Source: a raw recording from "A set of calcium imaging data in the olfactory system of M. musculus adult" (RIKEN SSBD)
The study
Two-photon GCaMP imaging in living adult mice of olfactory sensory neurons and of mitral/tufted cell dendrites in olfactory bulb glomeruli, under controlled nasal airflow and odor. Series vary airflow rate, odor, dilution, and periodic versus continuous airflow.

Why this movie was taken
It is one trial of a concentration series, here butyric acid 1:900 (odor and dilution inferred from the file label). The mouse is tracheotomized; artificial sniffing runs at one cycle per 0.6 s (inferred). GCaMP3 reports calcium in mitral/tufted cells (dendrites in glomeruli, inferred). Both panels show the same 509 x 24 µm strip. Top: fluorescence in gray. Bottom: dF/F against the mean of 48-53 s, with 4 µm blur: black no change, red +30%, yellow +80%, white +150% or more, blue -25%, cyan -50%. The 207 frames, 0.106 s apart, each average 3 scans and cover 48.0-69.8 s of a 73 s recording. Stimulus times are not recorded; odor onset at about 55 s is inferred from other trials in the series. There is no motion or bleaching correction, the detector offset is not subtracted, and the fixed scale can clip. The trial was not selected and may be uneventful.

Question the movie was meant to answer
Does the calcium signal in this strip change around odor presentation at this dilution and, if so, where, when and in which direction?

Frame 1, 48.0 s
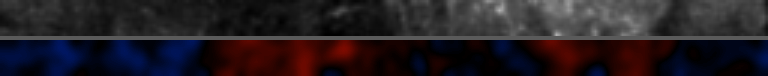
The strip crosses the glomerular layer of a living mouse's olfactory bulb, where mitral and tufted cells spread their apical dendritic tufts to collect input. In the mouse, each glomerulus pools axons from sensory neurons expressing one odorant receptor. Those axons release glutamate onto the tufts, while periglomerular and short-axon cells shape the response through inhibition. GCaMP3 brightens as dendritic calcium rises with synaptic drive and spiking, and calcium decay and sensor kinetics smooth that signal over hundreds of milliseconds. Because the mouse is tracheotomized, artificial sniffing sets nasal airflow independently of breathing. The trial asks whether dilute butyric acid excites some glomeruli, suppresses others, or does neither.

The tufts are now probably at rest before odor, with ongoing activity. Resting fluorescence is uneven: one broad territory is bright with fine punctate and thread-like neuropil, probably one or more densely labelled glomeruli, while the neighbouring stretch is dim. Parts of both sit modestly above their own baseline mean, and tissue toward the two ends sits slightly below. Such opposing patches could reflect spontaneous or sniff-driven activity, but slight brain movement or noise, especially in the dim stretch, could produce them too, so one frame cannot establish a response.

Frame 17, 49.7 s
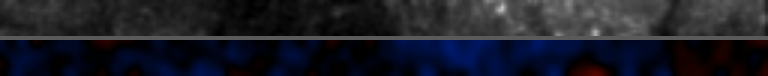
Before odor, the tufts rise and fall with the artificial sniff rather than holding a sustained response. The moderately dim territory, probably one glomerulus, and the near edge of the bright neuropil peak together near 48.2, 48.8 and 49.4 s at about +5-10%, and dip to or below baseline in between. The spacing of about 0.6 s matches the inferred sniff cycle. The far part of the bright neuropil peaks about 0.1 s earlier in each cycle, and the neuropil beyond its rounded border about 0.2 s later, so glomeruli probably receive airflow-driven input at their own phases. Elsewhere, airflow alone evokes responses in many glomeruli, through mechanically sensitive olfactory sensory neurons (PMC13116878, PMC8007577). Three cycles are few, and movement paced by the airflow is not excluded, though it would not easily give each territory its own timing.

The darkest stretch, above baseline at 48.0 s, settles as a thin curved process within it fades by about 49.2 s. That process may have lost calcium or slipped slightly out of focus. Its fading makes drift a real alternative for the early elevation there.

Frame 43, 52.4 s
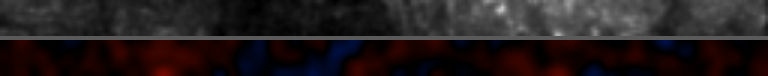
The tufts keep pulsing with the airflow, with no lasting calcium change before the inferred odor onset. The near bright neuropil peaks at about 50.0, 50.5, 51.2, 51.8 and 52.3 s, and the moderately dim territory keeps the same beat, each swinging about 5% around rest. This regular spacing of about 0.6 s strengthens the link to the inferred sniff cycle. The far part peaks on the same period, about 0.1 s ahead of the near part, so the two share the rhythm but not its timing.

The neuropil beyond the rounded border runs about half a cycle behind the far part, low at 51.1 s and high at 51.4 and 52.0 s. Neighbouring glomeruli probably receive airflow-driven input at different sniff phases, as sensory neurons with different receptors differ in mechanical sensitivity; inhibition through periglomerular and short-axon cells could also set the timing. Movement explains this less well, because each phase fills a whole territory and stops at its border, and no sideways shift follows the beat. Small changes in focus remain possible.

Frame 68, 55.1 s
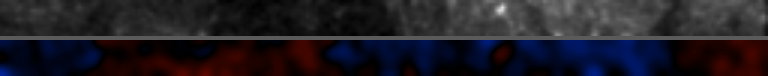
The tufts still pulse only with the airflow, and by the inferred odor onset no sustained response has begun. The far part of the bright territory rises at 52.9, 53.4, 54.1 and 54.7 s, about 0.6 s apart. The 52.9 s rise is the largest, at about +12% and nearer +20% in places, up to its rounded border. The near part follows about 0.1 s later in each cycle at about +1-5%. This supports at least two units within the bright territory, probably separate glomeruli whose tufts receive different sensory neuron populations.

Each rise is gone within about 0.4 s because the next trough of the sniff cycle follows, so no movement is needed to explain the fast fall. Neuropil beyond the border again runs about half a cycle out of step, high at 53.8, 54.4 and 55.0 s while the far part is low. Out-of-phase airflow input or reciprocal inhibition could produce that. The far part's dip at 55.1 s is the regular trough of this rhythm and is not evidence of odor suppression.

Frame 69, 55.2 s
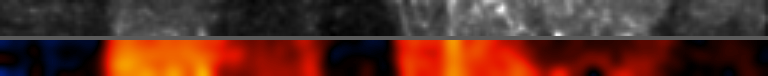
The mitral/tufted tufts suddenly take up calcium in several territories, the first change here that looks like an odor response. Within about 0.1 s, the moderately dim territory climbs to roughly +50-60%, its dimmer neighbour to about +20-30%, and the near part of the bright neuropil to about +40%, more along one narrow band. Probably butyric acid has reached the nose, and sensory neurons tuned to it are releasing glutamate onto these tufts, opening NMDA receptors and voltage-gated calcium channels. The rise begins when the next airflow-locked rise was due, so the first odor-laden sniff probably sets its timing.

The rise stops at the territories' borders: the dark gap between dimmer neighbour and bright neuropil, and both ends of the strip, stay near baseline, as expected if only some glomeruli receive sensitive receptor input. The bright territory's far part rises only weakly, strengthening the case for separate units within it. Fine processes at its near edge look sharper, so a focus shift may contribute, but earlier airflow-locked swings were only about 5-10%. Whether this persists will separate odor drive from a transient.

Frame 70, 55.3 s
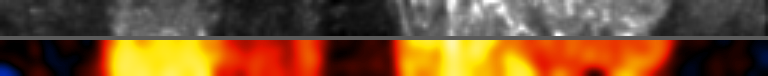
The mitral/tufted tufts keep loading calcium, and the response now recruits the far part of the bright territory, which was barely involved 0.1 s ago. The moderately dim territory and the near part of the bright neuropil reach about +80-100%, while the far part jumps from weak to roughly +40-60%, right up to its rounded border. The dimmer neighbour climbs less, to about +30-45%.

The far part's lag and smaller rise probably mean weaker or later sensory input, for example from receptors less sensitive to butyric acid, though mitral/tufted recruitment or local inhibition could also set the timing. GCaMP3's own rise time blurs differences this short.

The dark gap and the strip's ends remain close to baseline, so excitation is still confined to particular glomerular territories. The neuropil brightens throughout each territory while its fine pattern stays in place, so a focus shift now explains much less of the rise.

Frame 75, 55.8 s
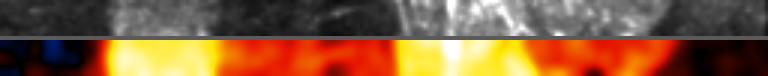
The odor response is holding, and the tufts now load calcium in a second wave. The near part of the bright neuropil peaks around 55.4 s, sags to roughly +60-80% at 55.6 s, then exceeds +100%, with its narrow band reaching the top of the scale. The far part falls to about +25-30% before partly recovering. The two rises start about 0.5-0.6 s apart, the same spacing as the pre-odor pulses, so the next artificial sniff probably delivered more odor before calcium cleared.

The moderately dim territory sags less, from about +100% to +86%, and ends near +113%, suggesting steadier or stronger drive. Its dimmer neighbour peaks 0.1-0.2 s later, at 55.5-55.6 s, and is falling while the others rise again, so its input or local inhibition probably follows a later phase of the sniff.

The dark gap, quiet until 55.5 s, reaches about +30-40% as its thin curved process reappears. Late dendritic recruitment is possible, but that process also changed visibility before odor, so refocusing could contribute, and the very low baseline inflates dF/F.

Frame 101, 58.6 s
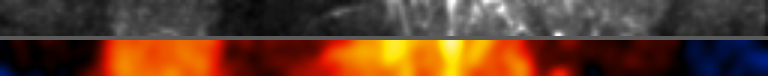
The glomerular territories now separate by how long they stay active, while each sniff still drives them. Mitral/tufted tufts in the moderately dim territory and near bright neuropil pulse every 0.6 s. From 55.9 to 58.3 s their peaks ease from about +115-125% to +85-105%, and the lows between fall to about +50-60%. The 58.6 s frame catches such a low, so it shows sniff phase more than fading odor. The far part adapts much faster, each peak smaller than the last, from about +47% at 55.9 s to +19% at 58.4 s. Receptor adaptation or presynaptic or periglomerular inhibition could curtail it.

The dimmer neighbour pulses at 56.2 and 56.9 s near +50%, then fades to about +10-15%. Neuropil from the curved process to the bright edge instead climbs to about +85% by 57.1 s and then pulses in step, which makes refocusing a weaker explanation and suggests a separate, faintly labelled, late-recruited glomerulus.

Neuropil beyond the rounded border rises to about +20% at 56.2 s, about 0.2 s after the strong responders. From 57.5 s it sits about 5% below baseline and its airflow pulse almost disappears, while its neighbour keeps pulsing. Movement would not silence one territory alone, so odor has probably removed its ongoing input, by sensory adaptation, odor antagonism at the receptor or lateral inhibition.

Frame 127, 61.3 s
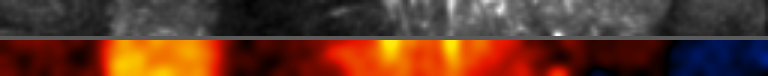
The mitral/tufted tufts keep answering each sniff, so the low at 58.6 s was one trough in a continuing response. The moderately dim territory peaks at about +80% and the near bright neuropil at about +95-100% at 58.9, 59.5, 60.1 and 60.7 s, falling to about +50-60% between. The narrow band reaches +125-130%. The late-recruited neuropil and, weakly, the far part, at about +15%, pulse with them. Sensory input rising and falling with each airflow pulse therefore still paces calcium, and adaptation in the strong responders is now slight. The three differ by less than 0.1 s in phase, closer together than before odor, as if shared odor input overrides their separate airflow timing.

The next pulse fails in part: after a lower trough near 61.1 s, the moderately dim territory recovers only to about +60%, and the near bright neuropil to about +45%. Weaker odor delivery would fit a drop in both; lower sensitivity or stronger inhibition in the bright territory could explain its larger loss.

Neuropil beyond the rounded border stays about 6-8% below baseline with almost no pulse. Its neighbours still pulse, so lost airflow input or lateral inhibition explains it better than drift or bleaching, which would leave a pulse.

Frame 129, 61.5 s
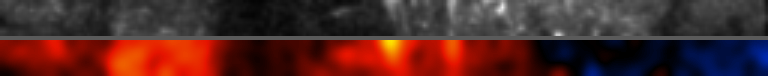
The mitral/tufted tufts are losing calcium as the weak pulse at 61.3 s fades. In 0.2 s the moderately dim territory falls from about +60% to +35%, and the near bright neuropil from about +40% to +20%. The near bright neuropil is now lower than in any trough since odor began, and the moderately dim territory matches its lowest, so this is more than the usual lapse between sniffs: odor drive is probably ending. The pace of the fall resembles earlier ones between sniffs and needs no tissue movement. Two narrow bands, probably dendritic processes, diverge: the one at the near edge holds about +80%, while the other falls from about +65% to +35%.

Neuropil on the other side of the moderately dim territory, toward the strip's end, instead rises from about +8% to +17%, with patches near +25%. This is its largest rise so far. Its tufts have pulsed weakly throughout, slightly later than the strong responders, so they probably receive a stronger input or a release from inhibition as odor wanes.

The far part slips to baseline or slightly below, at the regular low of its sniff rhythm. The neuropil beyond the border stays about 6% low.

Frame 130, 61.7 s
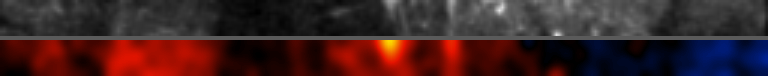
The mitral/tufted tufts go on clearing calcium, and no new airflow-driven input is evident yet. The moderately dim territory drops from about +35% to +20%, so it has lost about two thirds of its signal since 61.3 s. Most near bright neuropil fades to about +12%, consistent with shared loss of sensory drive. The falls between sniffs during odor were about as quick, so calcium clearance can account for this without a tissue shift.

The neuropil toward the strip's end, on the outer side of the moderately dim territory, now falls too, to about +10%. Its rise was brief, lasting a fraction of one sniff, as expected for a single late-phase pulse, and it came while the strong responders were already declining.

The narrow band at the near edge still holds about +75%, while the second slips to roughly +25%. The first is probably a dendritic process with stronger local input or slower calcium clearance, though its position at the strip's edge makes it sensitive to movement. The far part stays near or slightly below baseline, and the neuropil beyond remains low.

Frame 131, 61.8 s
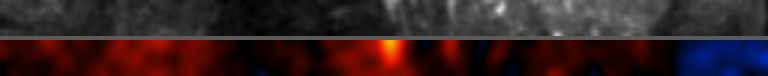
The mitral/tufted tufts keep losing calcium, but more slowly: the moderately dim territory eases from about +20% to +12%, and most near bright neuropil to about +3%. The shrinking steps since 61.3 s look like calcium clearance after sensory drive lapses, with a time constant of roughly a third of a second. The next sniff-driven rise is due, so odor may be ending; its presence or absence should help tell that from an ordinary trough.

The neuropil on the outer side of the moderately dim territory drops to about +6%, ending its brief rise. The narrow band at the near edge finally declines, to about +65%, and the second to roughly +10%. The first band's process probably clears calcium slowly or keeps some local input, rather than being fixed at a high level.

The far part returns to about +4%, rising again on its own sniff rhythm, while neuropil beyond its rounded border stays about 9% low without a pulse. The far part therefore still receives airflow-driven input as odor fades; the steady low beyond could reflect inhibition or lost sensory input.

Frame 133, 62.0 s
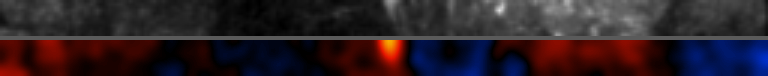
The mitral/tufted tufts have now nearly lost the odor response: the moderately dim territory falls to about +2%, and most near bright neuropil drops to about -6%. The sniff-driven rise due near 61.9 s has not come in either, so an ordinary trough is unlikely and odor drive has probably ended. The undershoot could reflect lingering inhibition or reduced ongoing input.

The far part instead rises to about +10% near 61.9 s, ending at its rounded border, and the neuropil toward the strip's opposite end rises with a slight delay to about +9%. Both keep the 0.6 s beat seen since before odor. Airflow is therefore still reaching the nose, and the silence of the strong responders is specific to them. The far part's puncta look slightly crisper, so a small focus change could add to its rise.

The second narrow band is back near baseline, while the one at the near edge holds about +65%. Its decline has paused, so slow calcium clearance alone fits less well; continued local input or a displaced process could explain it. The neuropil beyond the border remains low.

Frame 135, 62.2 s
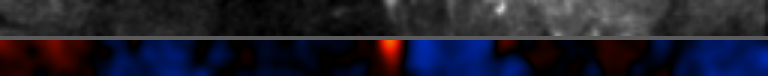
The mitral/tufted tufts now pass from losing their odor response to a shallow undershoot. The moderately dim territory goes from near baseline to about -6%, and most near bright neuropil deepens to about -10%, including the second narrow band, which was at baseline at 62.0 s. These were the strongest responders, so lingering periglomerular inhibition or reduced ongoing sensory input is a reasonable guess. Dips before odor were of similar depth but reversed within one sniff; here the due sniff brought no rise.

The far part loses its +10% rise and returns to baseline, and the neuropil toward the opposite end also eases. Both falls come at the low point of the 0.6 s rhythm, so they fit airflow-driven input and need no focus shift. Around the thin curved process, the late-recruited neuropil is also back near baseline.

Only the band at the near edge stays clearly elevated, at about +45%. Its decline has resumed, which fits slow calcium clearance or fading local input, though a displaced process is still possible. Neuropil beyond the rounded border remains about 9% low.

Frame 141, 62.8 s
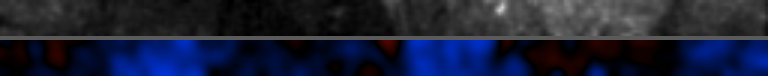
The far part of the bright territory takes up calcium again, apart from the strong responders. Its tufts climb within about 0.2 s to roughly +15% at 62.4-62.5 s, stopping near the rounded border, then return close to baseline by 62.8 s. This follows the 61.9 s rise by one sniff cycle, so airflow is still driving this glomerulus much as it did before odor. Somewhat crisper puncta still allow a small focus contribution.

The strong responders do not join in. The moderately dim territory sinks to about -13%, and most near bright neuropil to about -14%, with little or no airflow pulse, though both pulsed by about 5% before odor. Loss of the pulse together with the lower level makes depressed sensory input or lingering inhibition more likely than drift, which would dim a territory without silencing it.

The near-edge band declines fairly steadily from about +45% to +10%, as expected if a slow process is finally clearing its calcium. Neuropil beyond the border also stays about 9% low and without its pulse.

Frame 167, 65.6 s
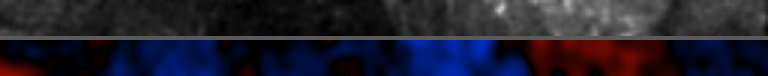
The tufts that responded most strongly to odor remain in a sustained undershoot, now more than 3 s long, and have largely lost their airflow pulse. The near bright neuropil holds about -12 to -15% and pulses by under 1%, against about 5% before odor; the moderately dim territory eases from about -13% to -7% and pulses by about 1.5%. Simple dimming by a seventh could not shrink a pulse several-fold, so drift or bleaching is an unlikely full explanation. Reduced sensory input probably underlies it, through sensory neuron adaptation or presynaptic inhibition. In other work, suppressed calcium in these cells usually comes with suppressed glutamate input (PMC8059884).

The far part pulses as before, at about +8-13% near 63.1, 63.7, 64.2, 64.9 and 65.5 s and near baseline between, so airflow still reaches the nose.

Neuropil beyond the rounded border climbs from about -9% to nearer -3% from 64.5 s, and its pulse begins to return, with peaks near 64.6 and 65.1 s. Level and pulse recover together, as expected if its airflow-driven input is being restored. The near-edge band has cleared by 63.5 s.

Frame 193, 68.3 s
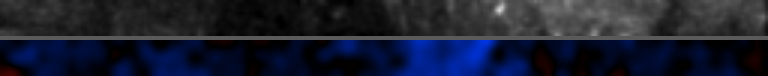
The two strongest responders now part ways in their post-odor depression. Tufts in the near bright neuropil stay about 13-15% below baseline throughout, so their undershoot has lasted roughly 6 s, and their airflow pulse remains near 1-1.5%. The moderately dim territory recovers gradually: its sniff-timed peaks move from about -2% at 66.1 s to +2% at 67.4 s, and its lows from about -8% to -4% by 68.3 s. Its pulse is still under half its size before odor, so ongoing input has returned only in part. Sensory neuron adaptation fits a slow, glomerulus-specific recovery; presynaptic inhibition would probably need to be renewed to last so long.

Neuropil beyond the rounded border is back near baseline, and its pulse has regained about two thirds of its pre-odor size, peaking at about +2-4% every 0.6 s. Its recovery while the near bright neuropil stays depressed argues against a change shared by the whole strip.

The far part keeps pulsing, but its peaks shrink from about +11% at 66.1 s to +4% at 67.8 s. The dimmer neighbour rises briefly to about +8% at 67.4 s. No territory shows a renewed odor response.

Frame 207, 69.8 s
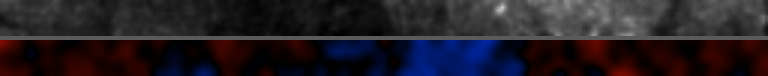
The mitral/tufted tufts end the trial without renewed odor drive, and the near bright neuropil is still depressed, about 9-13% below baseline some 7.5 s after it first undershot. That is slightly shallower than before, so recovery may just be starting. The moderately dim territory has come back to baseline, although its airflow pulse is still under half its pre-odor size. A depression confined to former responders, together with a weakened pulse, probably reflects lasting loss of ongoing sensory input; without full recovery here, a small drift contribution cannot be excluded.

The far part alternates with the neuropil beyond its rounded border: the far part is high at 68.5, 69.1 and 69.6 s, while the neuropil beyond is high at 68.7 and 69.3 s. Spacing of 0.5-0.6 s and the near half-cycle offset match the period before odor, so the two probably receive airflow input at different sniff phases again. Crisper far-part puncta at its highs leave room for some focus change, but movement alone would not have silenced one territory during odor while the other kept pulsing. By 69.8 s both are slightly raised.

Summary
Sensory neurons expressing one odorant receptor converge on a glomerulus and excite mitral/tufted tufts, where GCaMP3 reports calcium; local inhibition and airflow shape the response. From 48.0 to 55.1 s, the tufts pulsed by about 5% every 0.6 s, at a phase particular to each territory. At 55.2 s calcium rose abruptly in the moderately dim territory and the near bright neuropil, and more weakly in the dimmer neighbour; the bright territory's far part joined at 55.3 s. Every sniff then renewed the rise, with peaks above +110% in the strong responders by 55.9 s and still +80-95% at 60.7 s. The far part adapted within about 2.5 s, and a faintly labelled territory was recruited late. Neuropil beyond the rounded border rose briefly at 56.2 s, then sat 5-9% low and lost its pulse. The pulse at 61.3 s was weak, the next was absent, and the response was gone by 62.0 s. Both strong responders then undershot to about -14% with little pulse. By 69.8 s the moderately dim territory was back at baseline, but the near bright neuropil was still about 10% low.

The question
The movie answers this largely. Calcium clearly rises around the inferred odor onset: the 55.2 s frame shows excitation confined to particular territories, and 55.3-61.3 s shows it paced by the 0.6 s sniff and lasting for different times in each. Calcium also falls. Neuropil beyond the rounded border is low from 57.5 to about 64.5 s, and the strong responders are low from 62.2 s. In these territories the airflow pulse shrinks with the level while the far part keeps pulsing, so drift or movement is an unlikely sole cause. Without recorded stimulus times, a blank-air trial or repeats, this single trial cannot prove that butyric acid caused each change, nor show dilution dependence.

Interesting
1. Neuropil beyond the rounded border loses its airflow pulse during odor, from about 5% to under 1%, and regains it after 64.5 s. Its ongoing input may be removed by sensory adaptation, receptor antagonism or lateral inhibition. Confidence is moderate for the loss, low for the cause. Imaging glutamate or sensory terminals together with tufts would separate these; elsewhere, suppressed calcium usually comes with suppressed glutamate (PMC8059884).

2. After odor, the former strong responders undershoot and barely pulse with the airflow, the near bright neuropil for some 7.5 s. Sensory neurons there may stay adapted, blunting their airflow response too. Confidence is moderate, since slight drift could add to the low level. A calcium-insensitive marker, longer recordings, and sensory-terminal imaging with and without a GABA-B blocker would help.

3. Faintly labelled neuropil between the curved process and the bright edge is recruited late, reaching about +85% by 57.1 s, and then pulses with each sniff. It may be a separate glomerulus with slower input or polysynaptic drive. Confidence is moderate, because its low baseline inflates dF/F. Imaging terminals and tufts in two colours, across dilutions, would test this.

